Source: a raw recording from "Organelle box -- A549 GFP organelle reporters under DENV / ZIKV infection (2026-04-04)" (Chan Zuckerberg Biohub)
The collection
Live A549 human lung adenocarcinoma cells, each well carrying one GFP-tagged organelle marker, were imaged in 3D every 6 hours under three conditions: uninfected, Dengue virus and Zika virus. It lets organelles be compared across conditions. The GOLGA2 line has two sets of wells, with 18 fields per condition. Nobody chose this field for what it shows, and it may be uneventful.
This movie: one field of well B5, Dengue virus infection. Left, GFP-tagged GOLGA2, a Golgi marker, as a maximum projection that may not span the whole cell depth. Right, label-free phase, one plane, reconstructed from brightfield. Spinning-disk confocal; 0.352 µm per pixel. There are only 5 frames, at 0, 6, 12, 18 and 24 h after the first frame; filming began a few hours after virus was added, and the dose is not given. No channel reports which cells are infected. Cells can move, divide or detach unseen between frames. Fluorescence is reduced in size and shown at gamma 0.7 with fixed contrast; the brightest parts can saturate. Bleaching, drift and focus are not corrected. Fields of one well may overlap and are not independent replicates.

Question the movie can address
Over 24 h in a Dengue-exposed well, do the GOLGA2 signal and the cells' appearance in phase change, and if so how, compared with uninfected and Zika wells?

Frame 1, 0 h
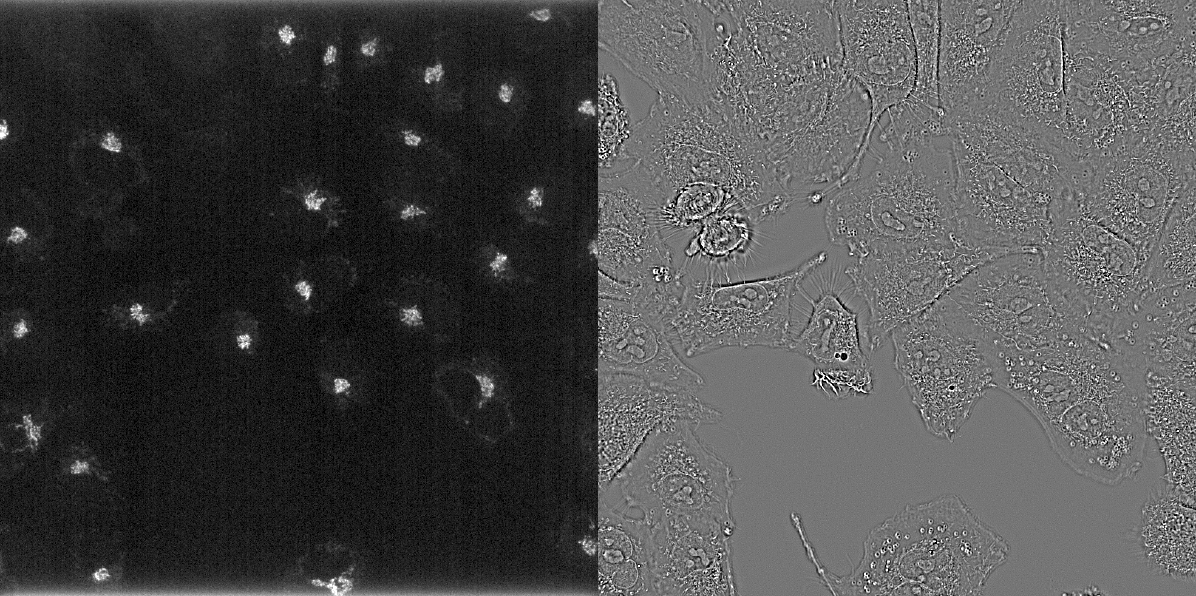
These are A549 cells, a lung epithelial line, carrying GFP-tagged GOLGA2 (GM130), a matrix protein on the cis face of the Golgi, where cargo arrives from the ER. In interphase, GM130 helps tether incoming vesicles and link Golgi stacks into a ribbon, which dynein gathers near the centrosome. From other work, dengue virus replicates on remodelled ER membranes; its particles bud into the ER and mature through the Golgi, where glycans are processed and furin cleaves prM. The experiment asks whether that burden alters Golgi organisation or cell health.

At this first time point, the secretory system looks intact. Most visible Golgi are single, compact clusters beside the nucleus, with convoluted ribbon texture in the close-up; a few send out short strands, within ordinary cell-to-cell variation. Most cells are flat and spread, with clear nuclei and nucleoli, and border a cell-free gap. Two adjoining rounded cells bristle with retraction fibres and show neither a compact Golgi nor scattered puncta. Their pairing suggests they are finishing division, but with no fragments visible, weak reporter expression explains the missing Golgi at least as well as mitotic dispersal; a few flat cells also lack signal. A small neighbour with a ruffled edge facing the gap keeps a compact Golgi, so it is probably migrating, although its dark round inclusions could mean stress. Nothing here identifies infected cells.

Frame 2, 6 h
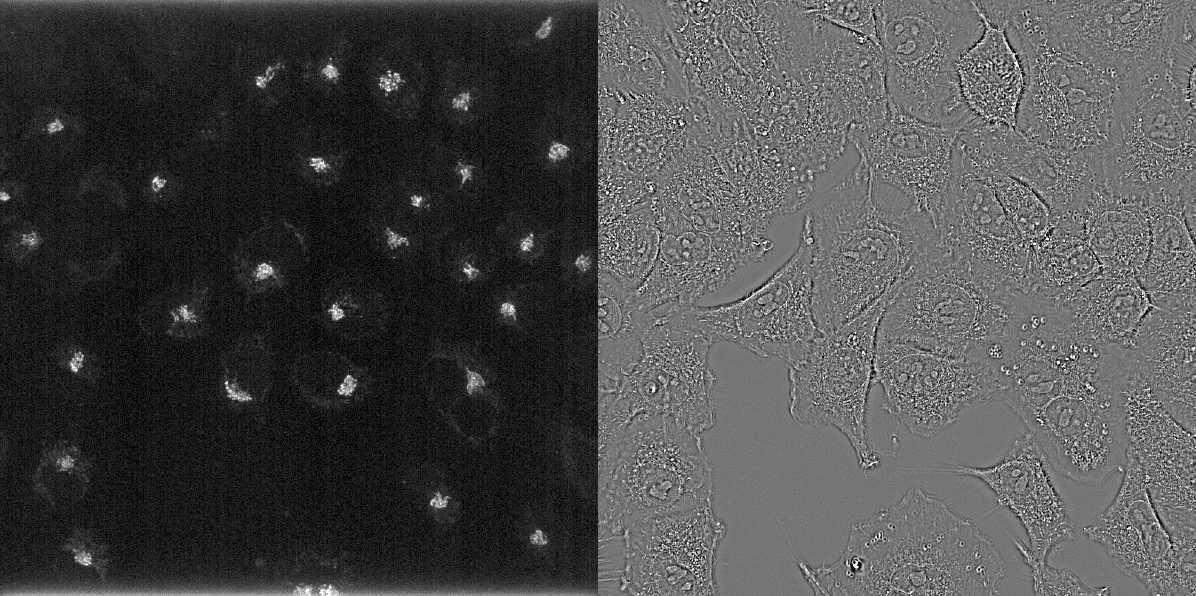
The Golgi ribbon holds together over these six hours in nearly every cell with visible reporter: GOLGA2 still forms one compact, convoluted cluster beside the nucleus, at similar brightness. Any dengue replication under way has therefore not visibly broken up the cis-Golgi here. One exception, near the top of the field, is a cluster resolved into separate granules in a narrowed, dense cell with thickened edges. That cell may be unlinking its ribbon before mitosis, or contracting under stress; one cell cannot separate these, or link the change to virus.

The two rounded cells are gone and two flat neighbours occupy their place, which fits respreading after division, though detachment or migration between frames is possible. These flat cells also carry almost no GOLGA2, so if they are the same pair, low reporter expression rather than Golgi dispersal probably explains the missing signal at 0 h. Cells are closing the gap, from about 18% of the field to about 11%: one reaches into it with a tapered process, and spindly cells now lie at its lower right. The round bodies over the binucleate cell at the right were already there at 0 h. They could be vacuoles or shed blebs, but the cell remains spread.

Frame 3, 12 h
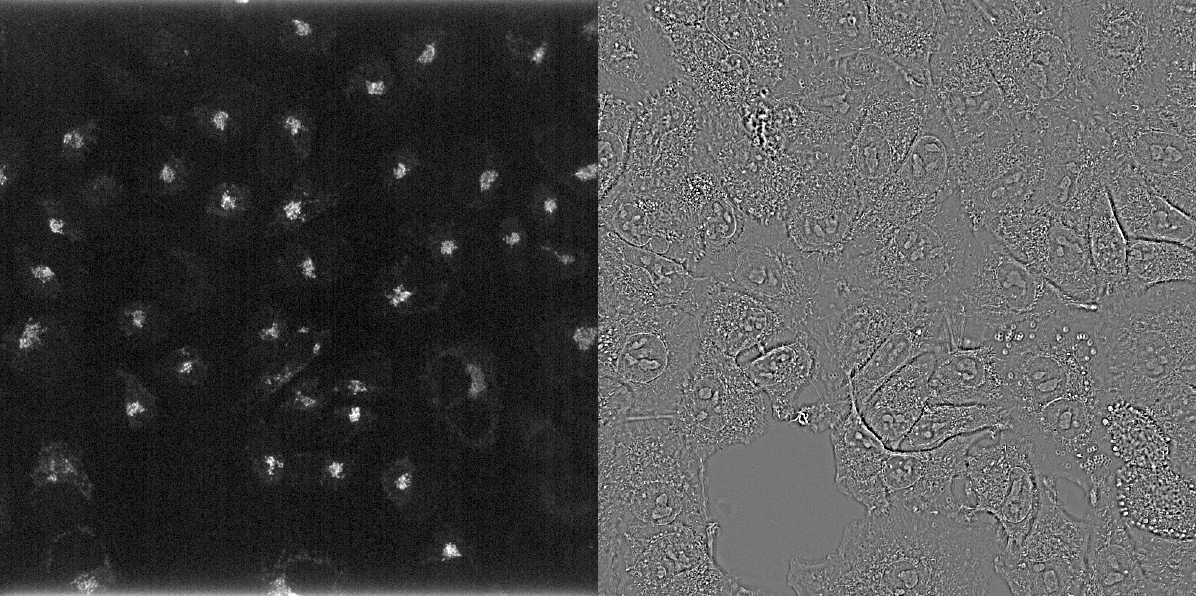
Most cells keep a working-looking Golgi architecture: GOLGA2 remains one compact juxtanuclear cluster at similar brightness, so there is still no field-wide dispersal. Two local exceptions appear. In the crowded, elongated cells above the gap, GOLGA2 lies in separate pieces, some strung along a cell's length. Their thick, bright-edged outlines suggest recently divided or squeezed cells, so the ribbon may be reassembling or stretched, though stress or infection could also unlink it. The large, apparently binucleate cell ringed by round bodies has kept its place, and its cluster has become broader, dimmer and less sharply textured, perhaps through loosening of the stacks or a shift in depth.

Cells have spread and moved into the gap, which is markedly smaller, so motility continues. Toward the lower right, two adjoining cells are packed with round granules or vacuoles and show little GOLGA2; stress is plausible, but weak reporter expression is too. A dense, fragmented body in the upper sheet is probably a dying cell or its remains. None of this identifies dengue as the cause.

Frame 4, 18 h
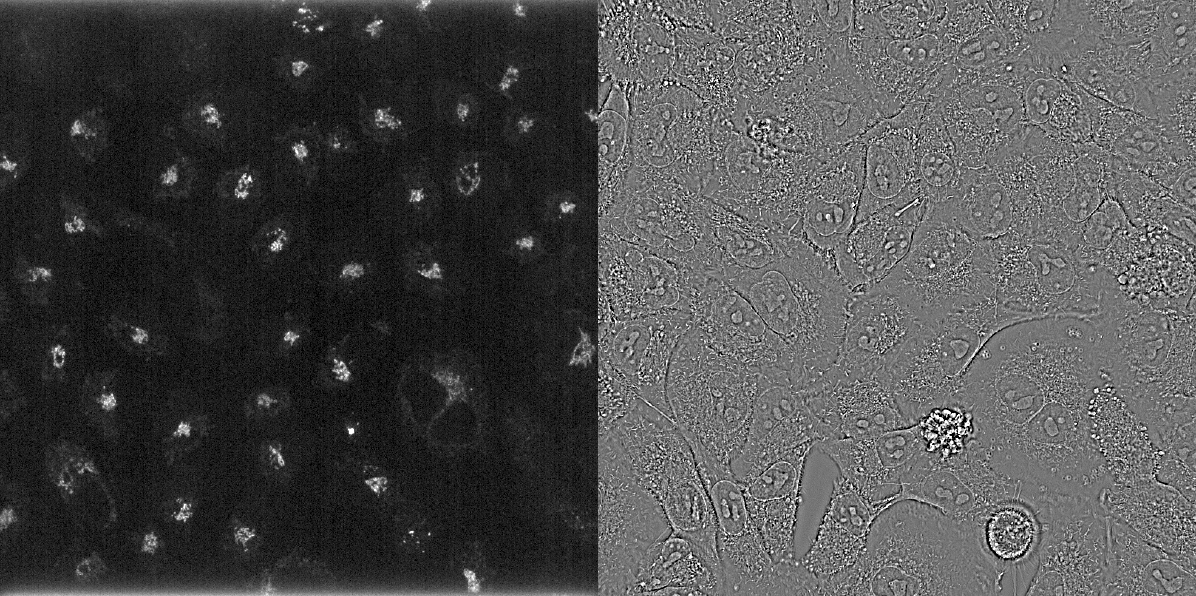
Most cells still keep a juxtanuclear Golgi, but the clusters have opened: compared with 12 h, many are more porous, irregular or split into pieces, and one is drawn out into a thin ring roughly 8 by 12 µm. In the uninfected fields examined, clusters stay compact at 18 h, so division and ordinary variation do not readily explain the shift. At the top edge, GOLGA2 lies in separate pieces where the cells are flat, a dispersal without rounding or blebbing.

Two cells show it coming apart in more familiar ways. Toward the lower right, a cell has rounded up, with GOLGA2 in faint scattered puncta. That fits mitosis, when GM130 phosphorylation is known to release p115 and promote Golgi disassembly (PMC6664238), though without visible chromosomes stress remains possible. Nearby, a shrunken, heavily blebbed cell, probably apoptotic, coincides with one very bright, condensed GOLGA2 spot, suggesting Golgi collapse.

The strung-out pieces above the gap are no longer seen, so that dispersal was probably transient, unless those cells moved or died. The large binucleate cell keeps a loose, reticular cluster; its renewed texture favours a spread Golgi over defocus alone.

Cells have nearly closed the gap, so the sheet remains motile. Infected cells are unmarked, so neither the loosening nor the death can be assigned to dengue in any one cell.

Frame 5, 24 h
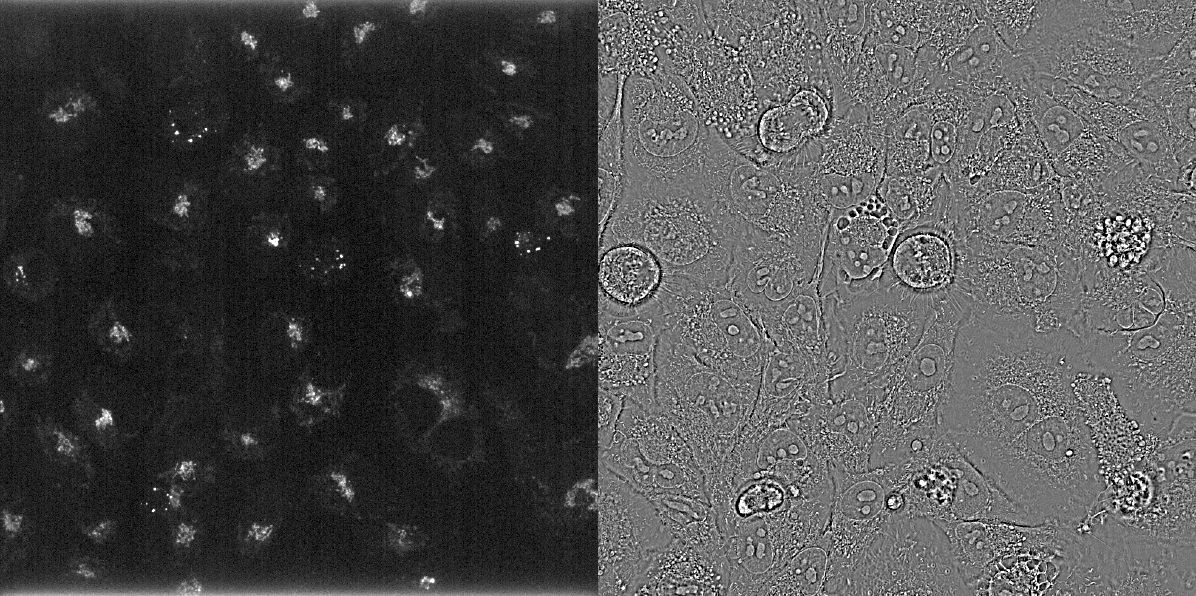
The sheet is still dividing at 24 h while several cells look to be dying, and the Golgi of the remaining cells stays juxtanuclear but loose. Three rounded cells, two in the upper half and one at the left edge, hold GOLGA2 as puncta. One looks like a doublet, probably in cytokinesis, and the others are smooth spheres, which fits mitotic Golgi unlinking, although chromosomes are not resolved. The cell that had rounded at 18 h is gone. A flat cell with a loose GOLGA2 cluster lies there, consistent with reassembly after division, but a vacuole-filled cell adjoins it, so its fate is uncertain.

Two dense bodies, one heavily blebbed on the right and one shrunken at lower left, also coincide with GOLGA2 puncta. These are probably Golgi fragments in apoptotic cells, where caspases are known to cleave golgins. Two further dense bodies lack distinct puncta. Two other cells have filled with large clear vacuoles while keeping a nucleus or spread outline, and each holds one compact, unusually bright GOLGA2 cluster. This may be swelling of the ER or endosomes, a different stress from blebbing. The binucleate cell keeps its spread, reticular Golgi, and cells have closed the gap.

Bright puncta mark division or death, whereas the looser clusters in flat cells are a broader change. Uninfected fields at 24 h also hold rounded cells with puncta, but their clusters stay compact, obvious dying cells are few and vacuole-filled cells are absent.

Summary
GOLGA2 (GM130) marks the cis-Golgi, which interphase cells keep as a linked ribbon near the centrosome and disassemble to divide. In this Dengue-exposed field, most cells kept a juxtanuclear Golgi for 24 h, but its clusters loosened after 12 h. At 0 h, compact clusters predominated beside a cell-free gap, and two rounded cells, probably finishing division, showed almost no reporter. Cells then spread and multiplied, shrinking the gap from about 18% of the field to 11% at 6 h and 4% at 12 h, nearly closing it by 18 h. Separated GOLGA2 pieces appeared in a dense cell at 6 h, in crowded cells above the gap at 12 h and among flat cells at the top edge at 18 h. At 18 h, a rounded cell held scattered puncta, while a blebbed, probably apoptotic cell coincided with one condensed spot. At 24 h, three rounded cells had puncta, probably in mitosis or cytokinesis, two probably dying cells held fragments, and two cells had filled with clear vacuoles around compact, bright clusters.

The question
The movie and a few comparison fields answer the question partly. GOLGA2 does not disperse throughout the cells here, but its clusters open. The share of each cluster's outline filled by GOLGA2 fell from a median of 0.87 at 0 h to 0.83 at 12 h, 0.76 at 18 h and 0.72 at 24 h (0.77 without rounded and dying cells). It stayed at 0.83 to 0.86 in two uninfected fields from two wells. Two other Dengue fields, one from a second well, loosened similarly, to 0.70 and 0.73, and one Zika field more strongly, from 0.79 to 0.55. Clusters dimmed in uninfected fields too, so dimming is not evidence of infection. Crowding alone explains the loosening poorly: at 12 h this field was about as crowded as the uninfected fields at 24 h, yet its clusters were still compact. In other work, dengue and Zika gave expanded or diffuse GM130 in Vero E6 and BHK-21 cells at 48 h (PMC8648732), in the same direction.

In phase, the sheet became confluent, and dense or blebbed bodies, probably dying cells, appeared from 12 h and numbered about four at 24 h, beside dividing cells. The two uninfected fields had rounded cells but at most about one such body each at 24 h, while the other Dengue fields and the Zika field had several. These are few fields and wells, and infected cells are unidentified, so the pattern fits an infection effect without proving it.

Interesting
1. One large, apparently binucleate cell stayed undivided from 0 to 24 h while its Golgi spread between the nuclei and most of its surrounding round bodies disappeared. It may be a polyploid or fused cell with altered centrosome organisation. Its persistence is fairly certain, the cause is not. Test with centrin, microtubule and DNA labels, plus dengue NS3 staining.

2. Heavily granular cells with little GOLGA2 lie in the right-hand part of the field from 0 to 24 h, though continuity of individual cells is unproven. They may be low expressers rich in lipid droplets or lysosome-like bodies, or stressed cells; granular cells also occur in an uninfected field. Confidence is moderate for the pattern and low for the cause. Test with endogenous GM130, lipid and lysosome dyes, and viral antigen.

3. At 24 h two cells are packed with clear vacuoles, yet their GOLGA2 is compact and bright. Similar cells appear in the other Dengue fields and the Zika field, but not in the two uninfected fields at 24 h. They may be infected cells with a swollen ER or endosomes. Confidence is moderate for the pattern and low for the cause. Test with ER and endosome markers, viral antigen and a caspase reporter.

4. GOLGA2 fragments look similar in rounded and blebbed cells at 24 h, whereas the dying cell at 18 h showed one spot. Death may pass through fragmented and condensed stages, so puncta counts alone could confuse mitosis with death. Confidence is low, from a few cells. Test with DNA and caspase reporters imaged every few minutes.

